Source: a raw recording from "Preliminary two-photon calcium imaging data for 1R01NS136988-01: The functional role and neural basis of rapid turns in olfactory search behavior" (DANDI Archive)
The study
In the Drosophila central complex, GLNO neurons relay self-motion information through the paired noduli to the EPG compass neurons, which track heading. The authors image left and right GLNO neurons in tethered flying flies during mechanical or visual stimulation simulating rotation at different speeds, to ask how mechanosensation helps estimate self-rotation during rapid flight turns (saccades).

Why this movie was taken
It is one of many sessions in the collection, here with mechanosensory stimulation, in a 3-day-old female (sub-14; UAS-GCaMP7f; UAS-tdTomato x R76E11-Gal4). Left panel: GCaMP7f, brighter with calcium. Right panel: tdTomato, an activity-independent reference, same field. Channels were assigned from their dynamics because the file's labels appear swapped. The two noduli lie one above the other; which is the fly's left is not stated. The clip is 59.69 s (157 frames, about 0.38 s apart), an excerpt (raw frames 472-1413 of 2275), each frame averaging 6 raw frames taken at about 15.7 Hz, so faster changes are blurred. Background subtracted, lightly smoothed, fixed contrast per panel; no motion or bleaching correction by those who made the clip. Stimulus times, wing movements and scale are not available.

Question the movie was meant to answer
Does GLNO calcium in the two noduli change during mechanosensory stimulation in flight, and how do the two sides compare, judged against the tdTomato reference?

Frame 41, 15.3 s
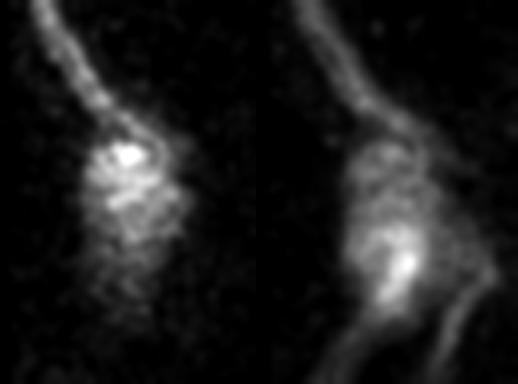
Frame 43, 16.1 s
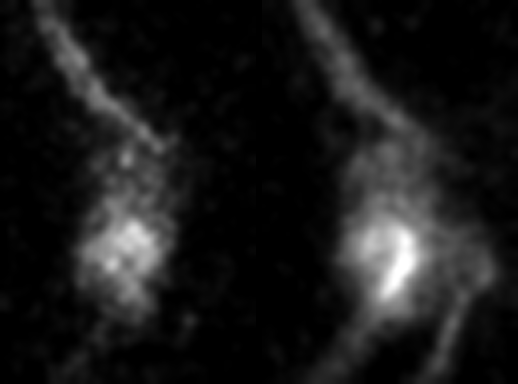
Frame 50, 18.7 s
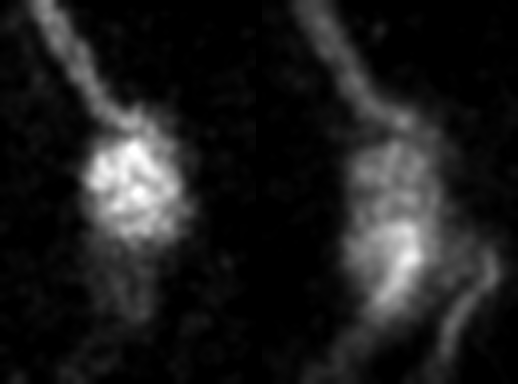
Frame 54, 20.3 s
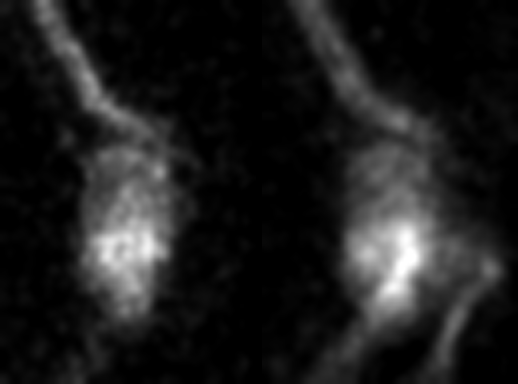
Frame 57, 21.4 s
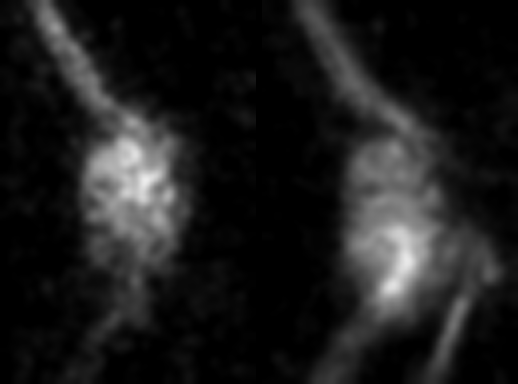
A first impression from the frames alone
Quiet gaps seem to follow lower-side bouts; upper-to-lower switches are direct. The clear joint lows all come after the lower GLNO arbor has led: 11.5, 16.8 and 35.6 s, with partial ones at 42.5 and 54.3 s. The upper side then takes over, directly or, after 16.8 s, following a brief joint rise. The best resolved switches in the other direction (15.7-16.1, 19.9-20.3, 52.8, 56.2 s) overlap, with the lower rising as the upper falls. Lower-to-upper switches can also be direct (21.0, 28.3 s), so the asymmetry is that gaps appear in only one direction. My notes treated joint lows as a general property, not a direction-dependent one. Lower-side drive may end before the opposite turn begins, or upper-side offset may release or recruit the lower side while the converse does not happen. Slow decay from the brighter upper arbor could also hide gaps on that side.

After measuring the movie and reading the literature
One-way quiet gaps do not hold up
In a flying fruit fly, two mirror-image brain regions take turns being active, and although the deepest moments of shared quiet in this one-minute clip (3 of 32 switches) all follow activity in the lower one, counting every switch in six clips from five flies shows no consistent one-way rule.

GLNO neurons feed self-rotation signals to the two noduli, and in this fly the two sides alternate strongly: the leading component of the GCaMP movie is upper against lower, and the traces correlate at -0.59. The question was whether moments when both sides are quiet occur only when the lower side hands over to the upper.

The needed tests at native frame rate, over the full session and against stimulus direction cannot be run here. What can be counted is this. The joint lows exist: the normalised sum falls to 0.05, 0.32 and 0.36 at 11.5, 16.8 and 35.6 s against a median of 0.97, all after lower lead. But 16.8 s is not a handover, because the lower side leads again. Of 32 switches, lows below 0.6 occur in 3 of 16 lower-to-upper and 0 of 16 upper-to-lower (p=0.23), while mean minima are 0.92 in both.

Evidence on the reader's side should be stated: 5 of 6 low episodes below 0.6 follow lower lead (p=0.22), the 3:0 count survives most ROI and threshold choices and coarser binning (3:0, 2:0). The test detects 4 of 4 inserted gaps but has only about 72% power for a shift of 0.3, and the interval on the difference is -0.23 to 0.21.

The pattern does not repeat. The same fly's other clip gives 2 of 15 against 3 of 16, its deepest low following the upper side. The five other movies pool to 12 of 46 against 14 of 47 (p=0.82), and stratified differences are near zero. Image side may not be anatomical side across flies, so pooling tests only the image-defined rule.

Averaging could contribute. In a toy simulation, symmetric drive with a slower upper time constant and six-frame averaging lowered minima at lower-to-upper switches, and the upper side does fall more slowly in this clip. Green deconvolution evens the counts, though green/red at 0.3 s keeps 3:0. The one-minute excerpt also limits the sample.

The best account is direction-independent joint lows, sampled too sparsely; their cause is untested. The record has no paper. The nearest opened result is Turner-Evans et al. 2017, where P-EN activity flip-flops between noduli as walking flies turn. No robust new effect is left.

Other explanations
1. Slower upper kinetics plus frame averaging create an apparent one-way gap (about 15% as main cause). For: in the main clip the upper falls by a median 0.24 per frame vs 0.35 for the lower and keeps 34% vs 16% after two frames; in a simulation with symmetric drive and 6x averaging, unequal time constants (0.7 vs 0.4 s, upper slower) lowered mean minima for lower-to-upper (0.74-0.78 vs 0.90-0.91) and raised their low rate slightly (0.16-0.20 vs 0.13), while equal constants gave no consistent direction; deconvolved green gives about equal counts. Against: the main clip shows no difference in means, maximum falls are similar (0.66 vs 0.73), the order reverses in the same fly's other clip (0.39 vs 0.31), and green/red at tau 0.3 s still gives 3:0. The simulation is a toy with chosen time constants.
2. A real circuit rule in which upper offset recruits or releases the lower side (about 4%). For: the three deepest switch lows are one-way. Against: no repeat in the same fly or in the stratified tests.
3. Stimulus schedule with a pause after one direction in this session (about 5%). Not testable.
4. Motion or focus (about 1%). The red channel follows green (r 0.98 upper, 0.79 lower), probably bleed-through, so it is not a clean reference; but red CV is 6-11% against 33-34% for green and shifts are small.

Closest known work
Nearest: PMC5440168 (opened), Turner-Evans et al. 2017. P-EN calcium in the paired noduli of walking flies 'flip-flops' as the fly turns; the right-left difference correlates with rotational velocity (R=0.65, 10 flies; Fig 2C by caption), and total P-EN activity is said to be roughly constant. Same: nodulus pair in antiphase. Differs: P-EN not GLNO, walking not tethered flight; no direction-dependent gaps in the passages read. Left as new: nothing robust; the antiphase in GLNO is a cousin of that result.
PMC9477501 (opened), Hulse et al. 2021: four GLNO neurons give input to PEN neurons; anatomy, no GLNO activity in the passages read.
PMC7793622 (abstract only): airflow-tuned ventral P-FNs; different cells and modality.

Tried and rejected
Green-only, green/red and rolling-normalised traces; deconvolution at tau 0, 0.3 and 0.6 s. Core and wide ROIs, 5-95 and 10-90 percentiles, linear detrending, four hysteresis thresholds, compared by means and counts. Coarser binning at two phases: main 3:0 and 2:0, same-fly clip 0:1 and 1:4. Preceding-leader test on all lows: no clip significant at any of three thresholds (smallest p 0.096, sub-16, where only 5 of 18 follow the lower side). Difference in spread: present in main and, in the same sense, in sub-16 visual (p=0.002, n=6 each), absent in the other four clips. My first report said frames 31, 46 and 94 were all dim on both sides; 46 and 94 keep a visible lower signal.

